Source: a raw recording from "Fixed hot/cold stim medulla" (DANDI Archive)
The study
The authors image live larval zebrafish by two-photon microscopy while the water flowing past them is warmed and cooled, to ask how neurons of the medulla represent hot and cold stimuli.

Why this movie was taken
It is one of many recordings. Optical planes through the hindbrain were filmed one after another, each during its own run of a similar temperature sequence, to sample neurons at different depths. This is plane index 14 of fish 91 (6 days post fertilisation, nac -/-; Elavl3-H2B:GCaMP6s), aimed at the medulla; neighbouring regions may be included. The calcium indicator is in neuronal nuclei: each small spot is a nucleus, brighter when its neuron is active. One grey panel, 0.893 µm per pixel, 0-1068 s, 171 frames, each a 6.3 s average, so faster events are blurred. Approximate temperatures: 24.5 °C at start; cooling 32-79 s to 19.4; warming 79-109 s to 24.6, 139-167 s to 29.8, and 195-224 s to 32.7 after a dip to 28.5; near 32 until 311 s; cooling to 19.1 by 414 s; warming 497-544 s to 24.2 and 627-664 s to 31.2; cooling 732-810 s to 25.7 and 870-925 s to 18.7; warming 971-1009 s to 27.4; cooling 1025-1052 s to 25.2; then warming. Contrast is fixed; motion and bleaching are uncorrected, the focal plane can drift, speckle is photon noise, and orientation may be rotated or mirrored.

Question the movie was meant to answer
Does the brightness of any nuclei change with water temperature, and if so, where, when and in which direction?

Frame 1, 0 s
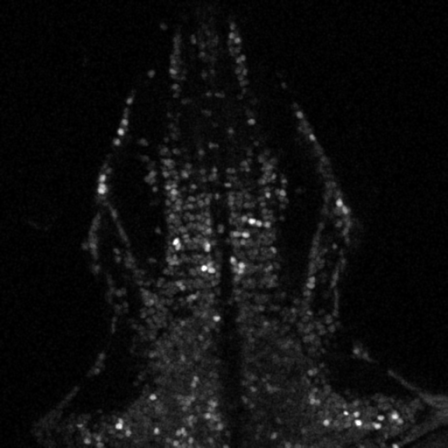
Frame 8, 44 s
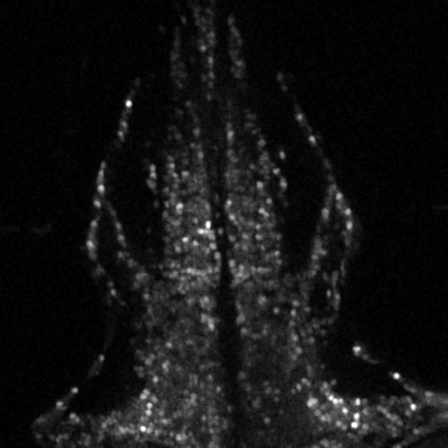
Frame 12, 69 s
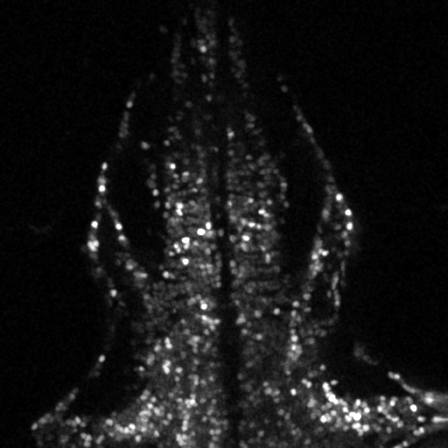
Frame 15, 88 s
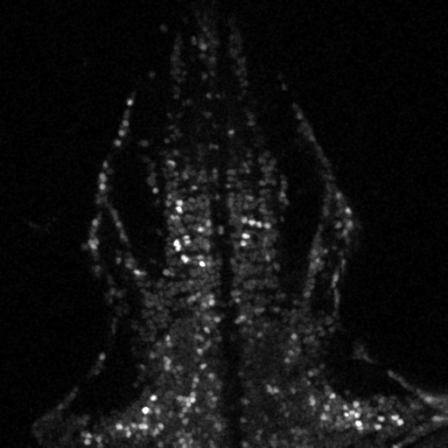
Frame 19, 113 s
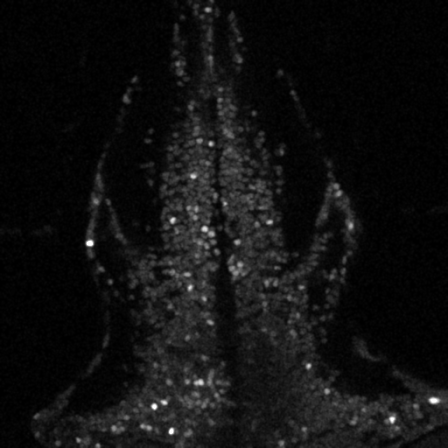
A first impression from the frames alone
The recording appears to open in a post-cooling state, perhaps carried over from before the first frame. Seen: the 0 s frame closely matches 823 s, just after cooling to 25.7 °C ended: same sparse narrow end, same row and clusters lit. By 25 s the tissue has moved to the intermediate depth with midline cells bright, as 854 s follows 823 s and as midline firing follows the cold rows at 471 and 980 s. Inference: the row and clusters bright at 0 s, and the midline rise at 6-13 s, which the notes treat as independent of temperature, may be the tail of a cooling or handling step between recordings. If so, the claim that the midline group can fire without any thermal cause loses its main support. Scan onset or a focus adjustment are alternatives; the opening shift is faster than most later ones.

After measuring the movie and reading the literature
Recording opens mid-drift through focus, cause unsettled
The first half minute of this zebrafish hindbrain movie looks like the minute after a cooling step, but the tissue settles faster than it does after known coolings, so either unseen cooling or a simple refocusing before recording could explain it.

The finding says the movie opens as if the fish had just been cooled. The pixels agree. Frame 1 looks most like the frames near 835 s, after cooling to 25.7 °C, and on anatomy alone frames 1-8 step in order through 828 to 872 s. The margin over other post-cold moments is small.

What moves is the focal plane. In the main movie anatomical depth follows temperature change with a memory of about 69 s (R2 0.947 from 157 s). At a steady 24.5 °C it should start near +0.1; it starts at -1.88. Read as leftover cooling, this equals 2.1 to 2.9 °C. Runs of fish 91 end warm and start at 24.7 °C in 4 of 4 planes, so cooling between back-to-back runs is expected, but the gaps are not recorded.

One test counts against cooling as the whole cause. The offset shrinks to 14% of its start in 25 s, where the thermal memory predicts 69%; no other steady-temperature stretch is as fast (0 of 29). A stage or focus move between planes, with settling, would be faster and would occur before every run. Some onset drift is present in 6 of 6 movies, yet only 2 of 6 open with a clear post-cooling sign; fish 71 opens differently, and the first frames of three other fish 91 planes match warm-period frames. A mixture is most likely, and the cause stays untested.

For the cells, the row of four and left cluster need no separate firing at onset: both lie inside the range of structure-matched frames. The midline group may carry real activity. Its right side beats all 10 matched frames at 0 and 6 s, but the left side at 13-19 s does not exceed the brightest matches. It is bright on 4 of 5 rising passes to varying degrees, dim on the rise at 100 s, and bright on brief falling passes at 489-496 s, so 'fires on recovery from cooling' is only a lead.

The first reader's practical point survives in weaker form: because the opening is a moving-focus period of unknown thermal history, the midline burst there is poor evidence of firing without a thermal cause. It is not evidence that cooling caused it. Focus motion imitating activity is well known (PMC7318612). The sensible step is to discard or model the first half minute and to read the log before frame 1; several minutes of steady 24.5 °C there would refute carry-over.

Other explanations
1. Refocus or stage move to a new plane, then settling: alone about 30%, or mixed with cooling about 45%. For: drift at onset in 6 of 6; too fast for the thermal memory; 0 of 29 steady windows as fast; explains odd first frames in the other planes and fish 71. Against: no independent record of such a move; the main opening happens to lie on the post-cooling path, though any move along the same focus axis would do so.
2. Laser or scan onset: about 5%. Excess bright cells over structure-matched frames are unremarkable in frames 1-3 (main 78-81st percentile; others 4-77th with one at 88th). An effect on the midline group alone is not excluded.
3. Row and cluster truly firing from cold: not needed at onset. Row brightness tracks depth (Spearman -0.86) more than temperature (-0.74), but one plane cannot separate the two.
4. Midline cells only entering focus: weakened, not excluded. See novel case.

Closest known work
PMC7318612 (passages opened): axial motion in two-photon imaging makes regions brighten and dim and creates false, correlated signals. Same: focus motion imitating activity. Differs: mouse synapses during running, with a reference volume. It notes that somata change relatively little with a few microns of displacement. Left over here: only that the motion is present at recording onset and elsewhere follows water temperature; this is a dataset-specific caution, not new biology. No nearer paper was returned; other hits were not opened.

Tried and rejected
PCA as depth (folds). Linear depth model on planes 1, 3, 11 (R2 0.12-0.60): no usable sign; in fish 71 (0.76-0.79) it implies prior cooling, but the opening itself lies at the opposite pole, so not counted. General scan-onset response: not raised. Saturation: under 0.03% of pixels in frames 1-8. Lateral motion: 3 px or less in the main movie. The earlier claim that the opening matches the rate of post-cold recovery: withdrawn after a check. Not testable: log before frame 1, run order and gaps. Averaging 15 raw frames (6.3 s) cannot create a drift over 5 frames but blurs its true speed; lack of motion correction leaves the focus drift in the data. The fixed contrast and gamma were inverted before measuring; no projection was used.

